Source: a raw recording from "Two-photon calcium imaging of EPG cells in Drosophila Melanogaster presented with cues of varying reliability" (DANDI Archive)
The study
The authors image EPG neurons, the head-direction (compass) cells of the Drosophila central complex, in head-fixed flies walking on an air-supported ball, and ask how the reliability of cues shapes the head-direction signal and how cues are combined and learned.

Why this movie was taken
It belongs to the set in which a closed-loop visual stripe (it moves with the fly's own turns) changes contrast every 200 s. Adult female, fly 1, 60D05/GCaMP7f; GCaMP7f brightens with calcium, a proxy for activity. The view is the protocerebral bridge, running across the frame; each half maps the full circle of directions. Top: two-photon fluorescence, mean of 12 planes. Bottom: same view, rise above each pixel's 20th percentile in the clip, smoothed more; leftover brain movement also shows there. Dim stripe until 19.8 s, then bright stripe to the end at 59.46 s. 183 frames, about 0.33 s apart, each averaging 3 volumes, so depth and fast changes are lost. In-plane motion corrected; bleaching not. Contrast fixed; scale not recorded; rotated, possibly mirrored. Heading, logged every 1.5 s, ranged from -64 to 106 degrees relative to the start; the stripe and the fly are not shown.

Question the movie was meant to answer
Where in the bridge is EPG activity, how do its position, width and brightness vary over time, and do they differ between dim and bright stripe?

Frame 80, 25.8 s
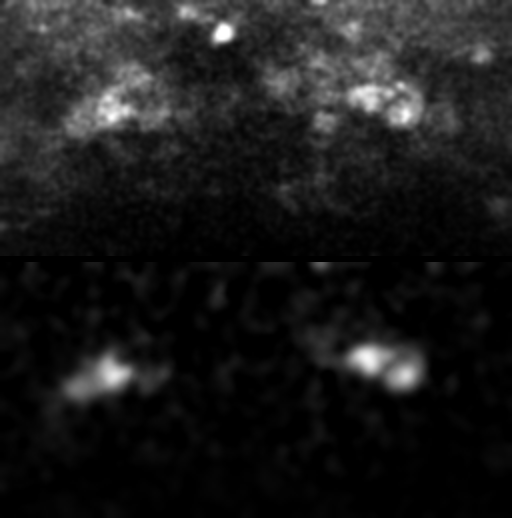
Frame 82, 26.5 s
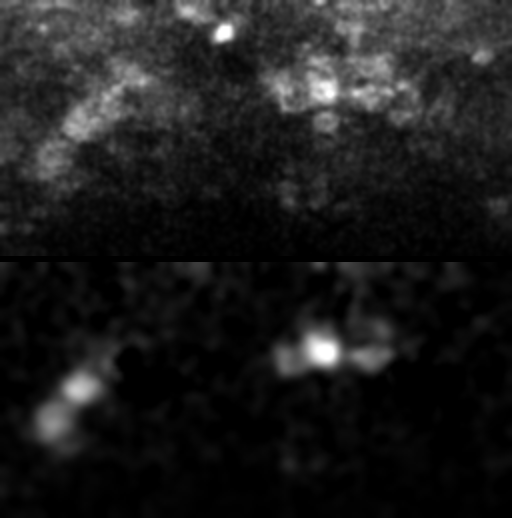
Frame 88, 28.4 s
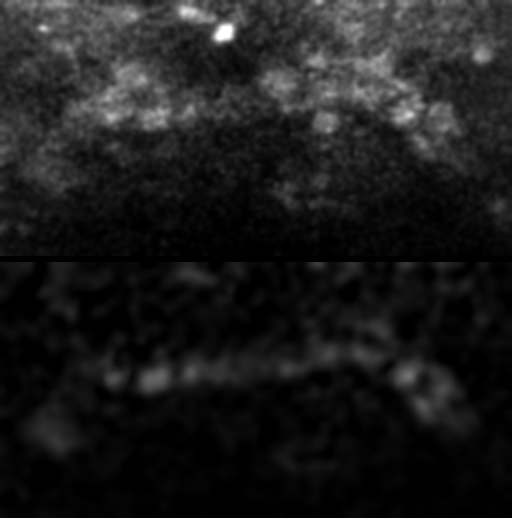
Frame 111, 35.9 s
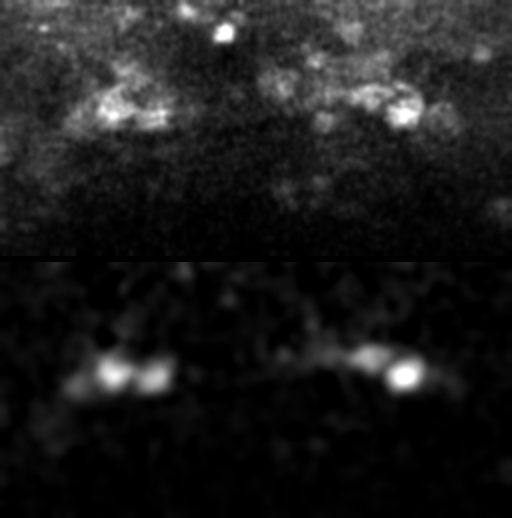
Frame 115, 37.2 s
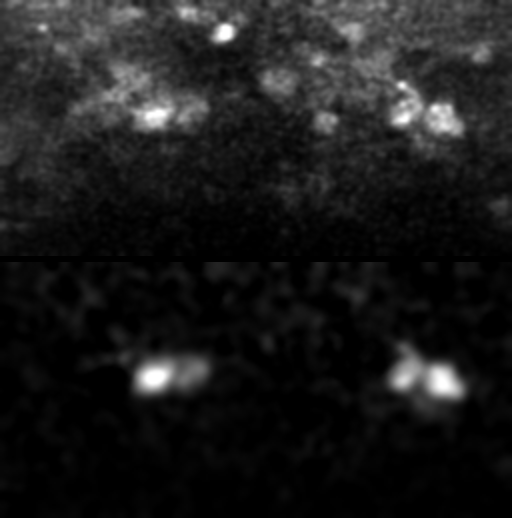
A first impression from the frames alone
EPG bump dissolves to weak activity in nearly all glomeruli for about two frames under the bright stripe, then re-forms close to its old place. Seen: a compact bump (still present at 27.1 s) is replaced at 28.4 and 28.7 s by a faint, near-continuous band along the bridge, including the midline and both lateral ends. The notes give a strong bump again by 29.1 s within about one glomerulus of its earlier position. The earlier bump lay mid-half, so weak labelling at the cut ends cannot explain the loss. Established: a ring attractor should keep one bump while a strong cue is present. Inference: a brief lapse of recurrent excitation or inhibition, with vision or residual activity reseeding the peak, or smear from very fast rotation. A real lapse and recovery would be informative about cue-driven reset.

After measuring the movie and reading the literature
Fly compass signal briefly spreads, then re-forms
Once in this one-minute movie, for about two-thirds of a second, the fly's compass activity stopped forming one clear peak and was spread around the map at near its usual total, with a weak peak on the far side; whether the peak swept, hopped or truly broadened cannot be told from these averaged frames.

EPG cells normally hold one activity peak in each half of the bridge, marking heading. In one event, in 2 of 183 frames of this fly (frames 88-89, 28.4-29.1 s, bright stripe), that single-peaked profile was lost. Ring-tuning amplitude fell to 0.06 and 0.11 from 0.42, with fit R2 of 0.32 and 0.22; a pixelwise analysis picked the same two frames. Reference somata, background and registration did not change.

The first description needs two corrections. Activity was redistributed, not weak in total: summed rise 533 and 596 against 629 +/- 107. The band was not even: glomeruli for the opposite side reached 0.42-0.79 of their own maxima at frame 89, and both halves pointed to 107-113 deg. The peak then came back about two glomeruli away (1-14 deg, from 256-284) and slid to 323 deg.

Why it happened is not settled. Single volumes and full-rate ball velocity are not available, and each frame averages 3 volumes and 12 planes. That averaging, with slow GCaMP7f decay, could itself turn a fast-moving peak into a band. I tested models. A lapse with only uniform activity fits the real frames poorly (SSE 1.04-1.14). But a control went against my first reading: a moving-bump model fits synthetic true lapses nearly as well as the true model (2 of 2), and BIC prefers it wrongly. Its fit to the real frames (0.69) is therefore no proof of movement. A model with an added far-side bump fits best (0.49) and needs no uniform term, but has 40 parameters. I infer a brief shift of activity to the far side and back, by sweep or hop (about 60%), against a truly broadened state with far-side bias (about 35%).

Other evidence against a sweep: speeds of 600-1100 deg/s are needed; decay-subtracted amplitude stays low; left-right agreement is weaker than usual; heading shows no large net turn, and net turning does not predict low amplitude in any of 6 movies, although 1.5 s sampling is coarse.

Equally deep events were found in 0 of 5 other movies; weaker ones in 4 of 5, all in dim stripe or darkness (frames viewed for three of these). One event 8.6 s after the switch says nothing about a role of the bright cue.

The source paper, the nearest known, discards time points with adjusted R2 below 0.5 and has an example of a poor fit. Such frames are thus known, not explained, in the passages read. Earlier fly and mouse work reports changing bump strength or total gain. What remains new is one described event.

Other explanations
1) A real, broadened state at near-normal total with a far-side bias, followed by re-forming (about 35%). For: amplitude already falling at frames 86-87; the same fly under dim stripe passed through low amplitude (0.18-0.29) at frames 11-15; low decay-subtracted amplitude; weak left-right agreement at frame 88. Against: only the purely uniform version is disfavoured; the biased version has not been fitted separately and is not excluded.
2) Two peaks coexisting: counted in the hop above; indistinguishable at 0.33 s per frame. The best-fitting hybrid is compatible with it, but has 40 parameters for 98 values and a worse BIC (-336 against -412 for movement), a criterion shown to be biased here.
3) Focus shift, registration or duplicate frame (about 2%): checks argue against.
4) Effect of the contrast switch or bright cue (about 3%): the event is 8.6 s after the switch, n = 1, and weaker flattening in other flies occurs only in dim stripe or darkness.

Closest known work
Nearest: PMC12321575 (opened, passages). Same data set; poor single-bump time points are recognised and removed. What is left as new is only a description of one such event: conserved total, weak antiphase peak, return about 2 glomeruli away.
PMC5440168, Turner-Evans 2017 (opened, passages): EPG PVA strength over time, PVA hidden below 0.025; bump amplitudes, not half-widths, vary with angular velocity; P-EN block weakens the bump. Differs: no such event in the passages read.
PMC10060160, Ajabi 2023 (opened, passages): mouse network gain (total activity) covaries with resets. Differs: total was conserved here; cue was shifted by the experimenter; seconds, not sub-second.
PMC13450861 (opened, passages): model with visual resets and off-ring excursion in larger resets; theory.
PMC9729112 (opened, passages): EPG bump amplitude against rotational speed up to 100 deg/s.
PMC9584540, PMC9286743 (abstracts only, not opened): ring attractor models.

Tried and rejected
- Moving-bump fit as evidence for movement: rejected after the synthetic control. My first reading leaned on; the far-side preference is kept, the probability of a sweep lowered.
- Uniform-only lapse: disfavoured.
- Loss of total activity: rejected.
- Focus, registration, duplicate frames: no evidence.
- Full net revolution on the ball: unlikely from the unwrapped heading, though a bump path with -1 winding fits about as well as 0.
- Net turning per 1.5 s against lowest amplitude: no relation in 6 of 6 movies (rho -0.18 to 0.24, all p above 0.14). This does not support fast turning as the usual cause, but the sampling is too coarse to reject it.
- Path detail is not trustworthy.
- Not possible here: single volumes, single planes, 50 Hz velocity, the rest of the recording.

